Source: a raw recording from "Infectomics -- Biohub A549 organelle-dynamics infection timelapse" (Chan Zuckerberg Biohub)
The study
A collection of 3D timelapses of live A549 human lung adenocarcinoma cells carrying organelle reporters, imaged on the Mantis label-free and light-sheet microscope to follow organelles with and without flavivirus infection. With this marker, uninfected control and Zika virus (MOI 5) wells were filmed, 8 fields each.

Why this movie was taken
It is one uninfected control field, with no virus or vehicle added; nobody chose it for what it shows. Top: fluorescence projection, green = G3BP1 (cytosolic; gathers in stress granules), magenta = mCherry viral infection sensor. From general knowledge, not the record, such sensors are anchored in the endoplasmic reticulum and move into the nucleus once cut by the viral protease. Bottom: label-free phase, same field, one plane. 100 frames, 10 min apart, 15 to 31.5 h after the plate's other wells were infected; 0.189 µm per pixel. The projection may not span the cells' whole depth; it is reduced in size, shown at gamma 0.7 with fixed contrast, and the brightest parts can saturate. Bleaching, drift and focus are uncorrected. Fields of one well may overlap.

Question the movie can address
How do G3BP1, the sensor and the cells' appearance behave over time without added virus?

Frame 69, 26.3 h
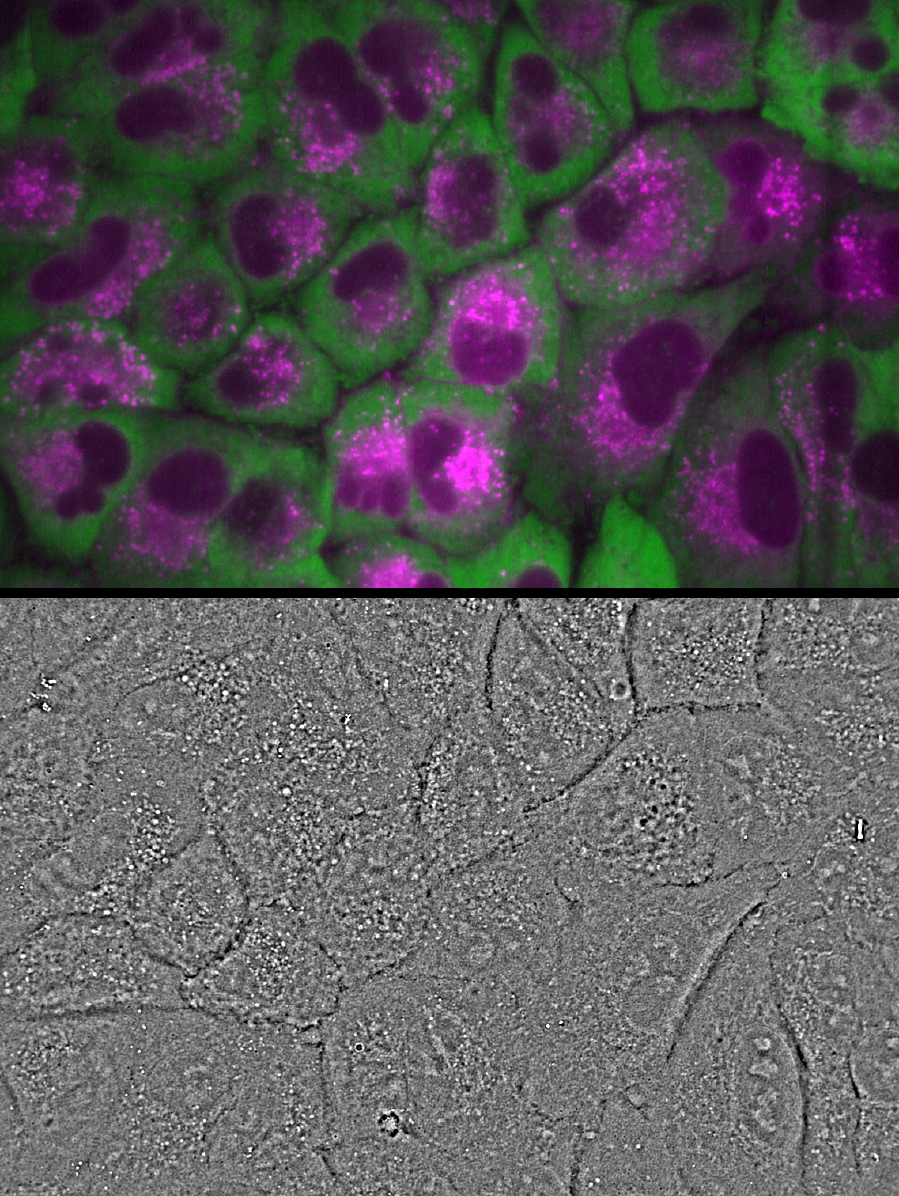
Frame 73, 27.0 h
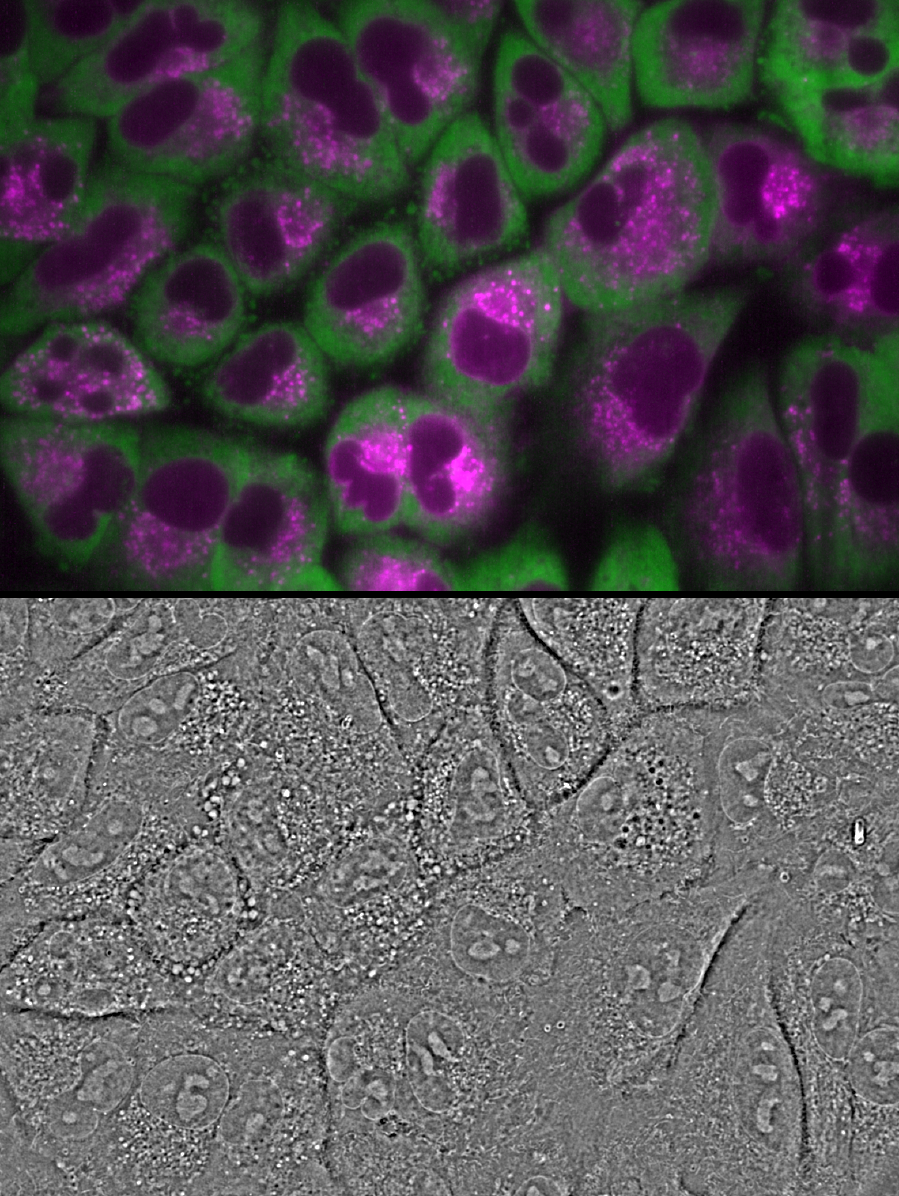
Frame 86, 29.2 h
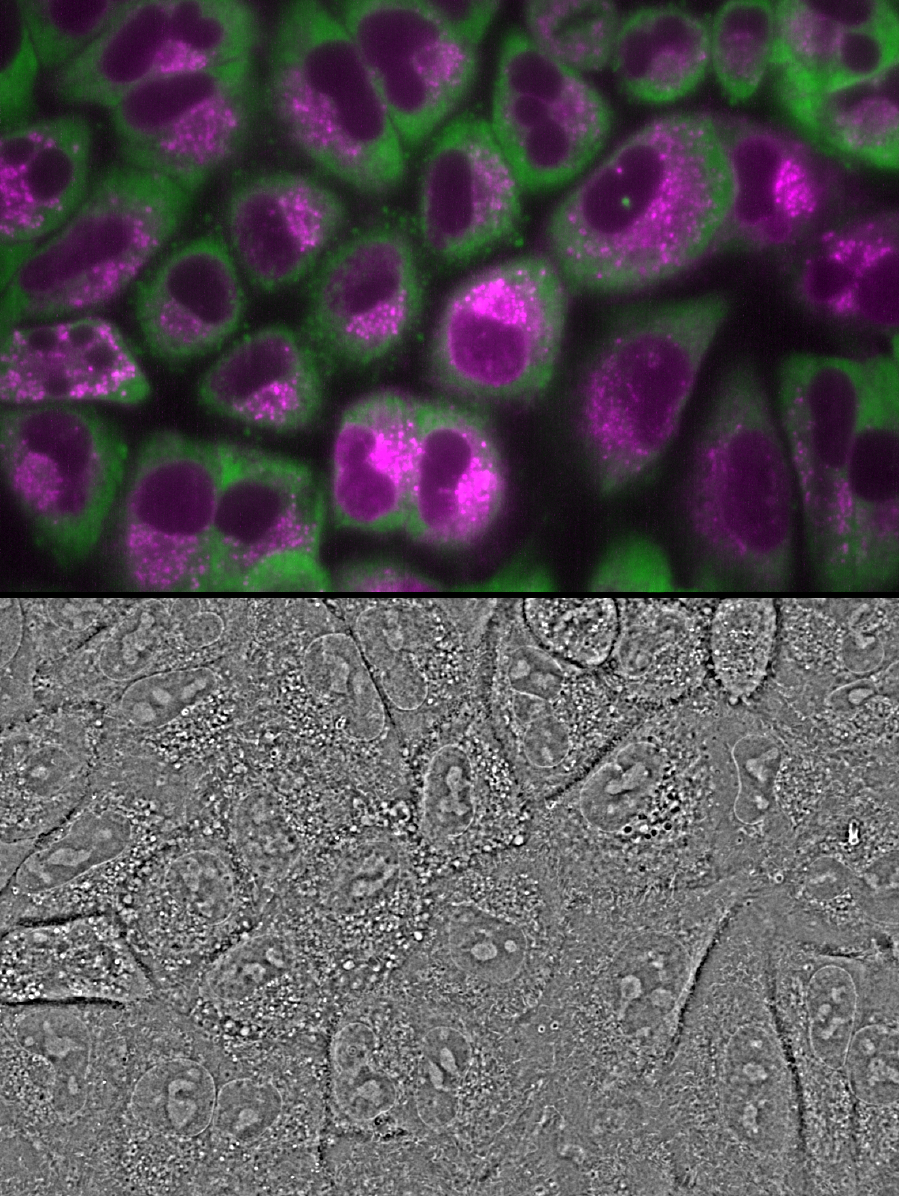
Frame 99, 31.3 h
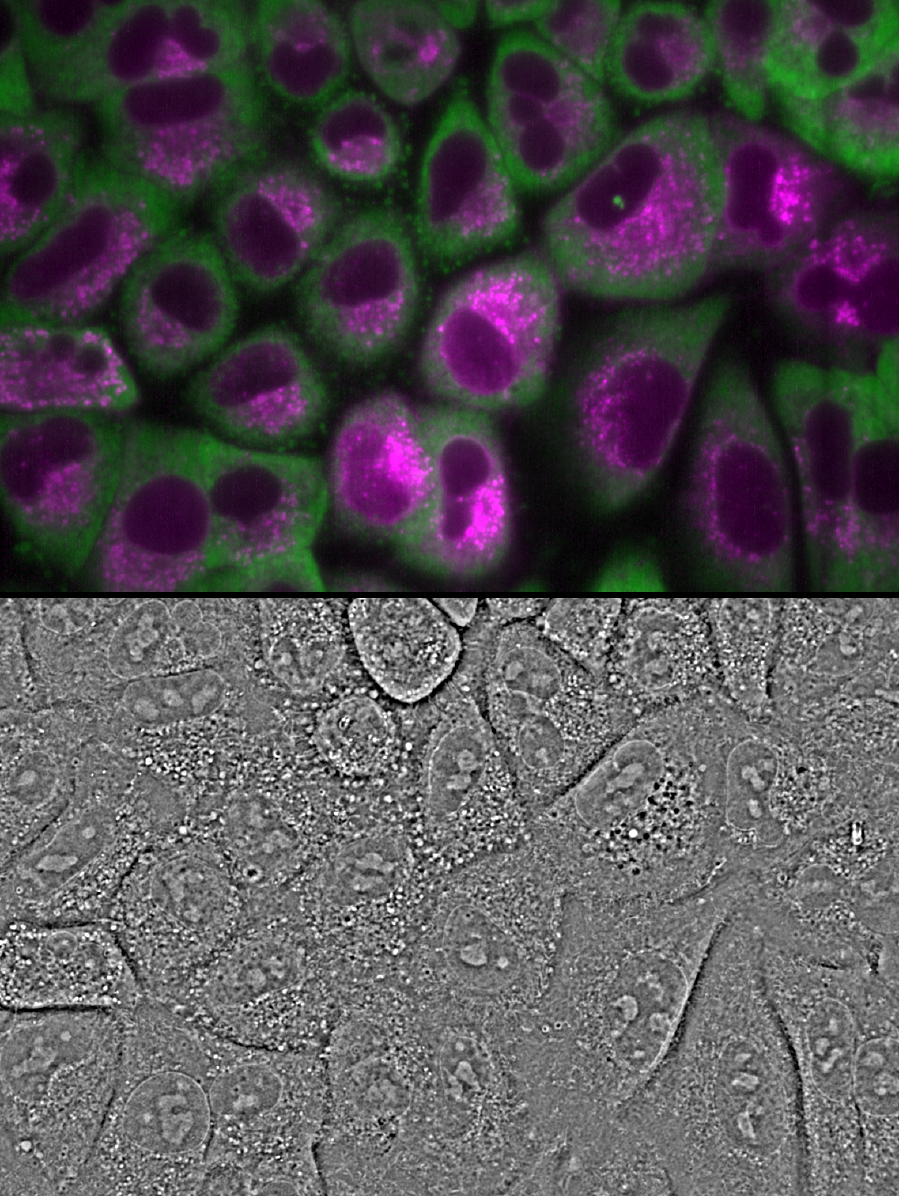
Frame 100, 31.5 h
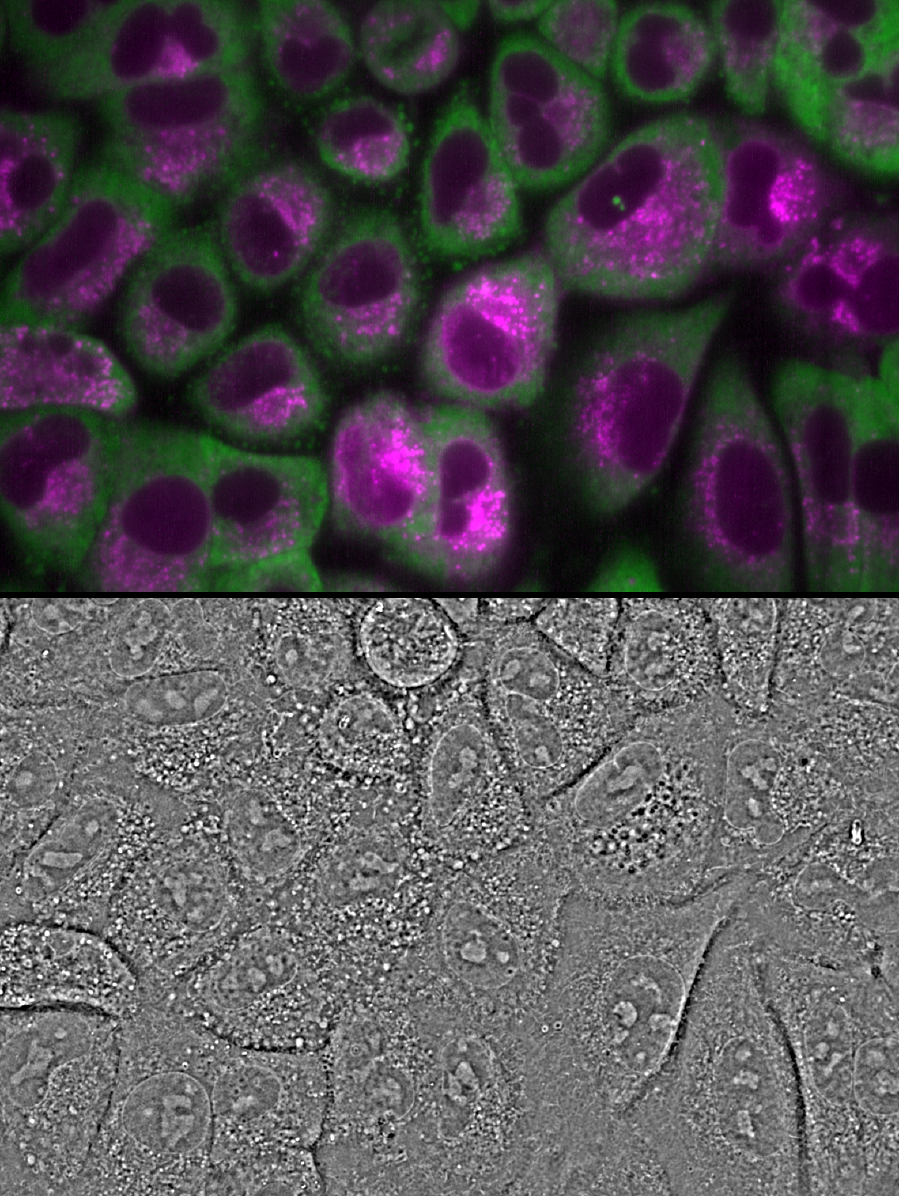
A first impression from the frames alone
Long-lasting rows of G3BP1-containing beads outside interphase cells. From about 25.8 h small G3BP1 beads dot the spaces between cells, matching rows of droplets in phase, and remain for more than five hours. Mitotic blebs here vanish within tens of minutes. The beads are plentiful around the central and left-central cells and sparse around the large lower-right cells, so height of focus alone may not explain them. They hold cytosol and little sensor. Stable apical protrusions, beaded retraction fibres, migrasome-like bodies or shed vesicles are candidates. A rising focal plane could have revealed structures that were already present.

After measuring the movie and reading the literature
Some cells keep a fringe of tiny beads
In two wells of uninfected lung cancer cells, some cells, including three of six newly divided pairs followed by eye, were bordered for hours by rows of tiny cytosol-filled beads that look like surface blebs, although what they are was not tested.

What could not be tested comes first. There is no membrane or actin marker, no raw stack, and sampling is every ten minutes, so the identity of the beads and the cause of their appearance are inferred.

Seen. Late in this uninfected field, cells at the left-centre are bordered by rows of micrometre-scale beads carrying cytosolic G3BP1 and less sensor contrast, coinciding with droplets in label-free phase. Because the phase image is a single plane acquired differently, the fluorescence projection did not create them. It could, however, lay dorsal beads beside the outline, hide attachment stalks, and change how many are visible as focus shifts.

A detector requiring both channels counts 35.8 per frame before frame 57 and 85.0 from frame 66 there; the lower-right region goes from 28.6 to 34.8, and some 30-35 is background. Against this, counts in the same window drift upward in other fields without clear rows, for example 36 to 64 in B3_001000, and my gap-darkness matching was coarse. The firmer evidence on focus is that five early dark-gap frames count 25-50 and show few beads around the same cells. Focus probably contributes to the rise.

Clear rows occur in 1 of 4 other uninfected movies. In B1_000001, from another well, both daughters of one division are fringed for about eight hours; the count around them goes from 30.2 to 63.8, helped by extra free edge. Of six pairs followed by eye, three were fringed for hours and three were not, and one fringed cell was not seen dividing. The link with division is suggestive only.

"Long-lasting" holds for rows. Single beads mostly do not stay put: in B1, 24% are re-found within 0.76 µm after ten minutes, against 13% by chance and 83% for a simulated stable image. Rematch is still slightly above chance after an hour, so a small lasting subset is possible. Turnover speaks against fixed protrusions and settled vesicles, not against drifting ones.

Best explanation: continuing non-apoptotic surface blebbing on a subset of cells, about 65%; shed vesicles and focus alone about 15% each. No source paper exists. The nearest paper opened, PMC4807848, describes bleb-like protrusions storing excess surface on rounded cells. A 1973 cell-cycle study in its reference list may already describe blebbed G1 surfaces, but I did not read it. What is left is a new case of a known kind, with an unproven difference between pairs.

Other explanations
1. Focal height: about 15% as the whole cause, and a likely contributor to the rise. For: gaps darken late, visibility drops in bright-gap frames such as 69, counts drift upward in other fields, and my focus matching was weak. Against: five early dark-gap frames count 25-50 around the same cells; in B1 the fringe is seen appearing at division in a gap that is dark before and after.
2. Shed or drifting vesicles, including migrasome-like bodies: about 15%. For: some beads look detached, clumps occur in B1_001000, and low rematch fits drifting vesicles too. Against: rows follow each outline; settled, stationary vesicles would be re-found.
3. Beaded retraction fibres: under 5%. Straight footprints at rounding (main 62-63, B1 46-48) are gone once daughters respread.
4. Cell death: under 5%, nuclei intact. Mild light stress or culture age is not excluded; no dark control exists.
5. Stress granules or infection: not supported; the beads lie outside cell bodies in uninfected wells.

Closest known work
PMC4807848 (opened at passages) is the nearest paper opened: cells that round, including in mitosis, store excess surface in dense bleb-like protrusions; shown in CHO cells after detachment, with models. Same: dense small blebs after rounding. Different: here beads stay for hours on some respread A549 cells.
Porter, Prescott and Frye 1973, changes in surface morphology of CHO cells during the cell cycle (PMC2109012; title seen in that reference list, not opened): from memory, a blebbed G1 surface that smooths later, possibly the same phenomenon. Erickson and Trinkaus 1976, reserve membrane in microvilli and blebs (title only).
PMC10778383 (abstract only): only a subset of HT1080 cells in a culture blebs when induced. PMC3206950 (abstract only): larger interphase blebs.
Left as new: at most the hours-long fringe on some A549 pairs and not others.

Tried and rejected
Green-only detectors mostly picked up cytoplasm and nuclear texture and were discarded as whole-field measures; for the record, a check gave a left-central rise from about 70 to about 185, but B3_001000 also rose (94 to 160), as did B3_000001 (100 to 208) and B1_001000 (64 to 127). Two scripts gave no output. The intranuclear-dot control failed; a synthetic control replaced it, which tests detection but not real bead sway. The Zika rise was not read as beads. No tool calls remained for better focus matching or blind scoring of all divisions.

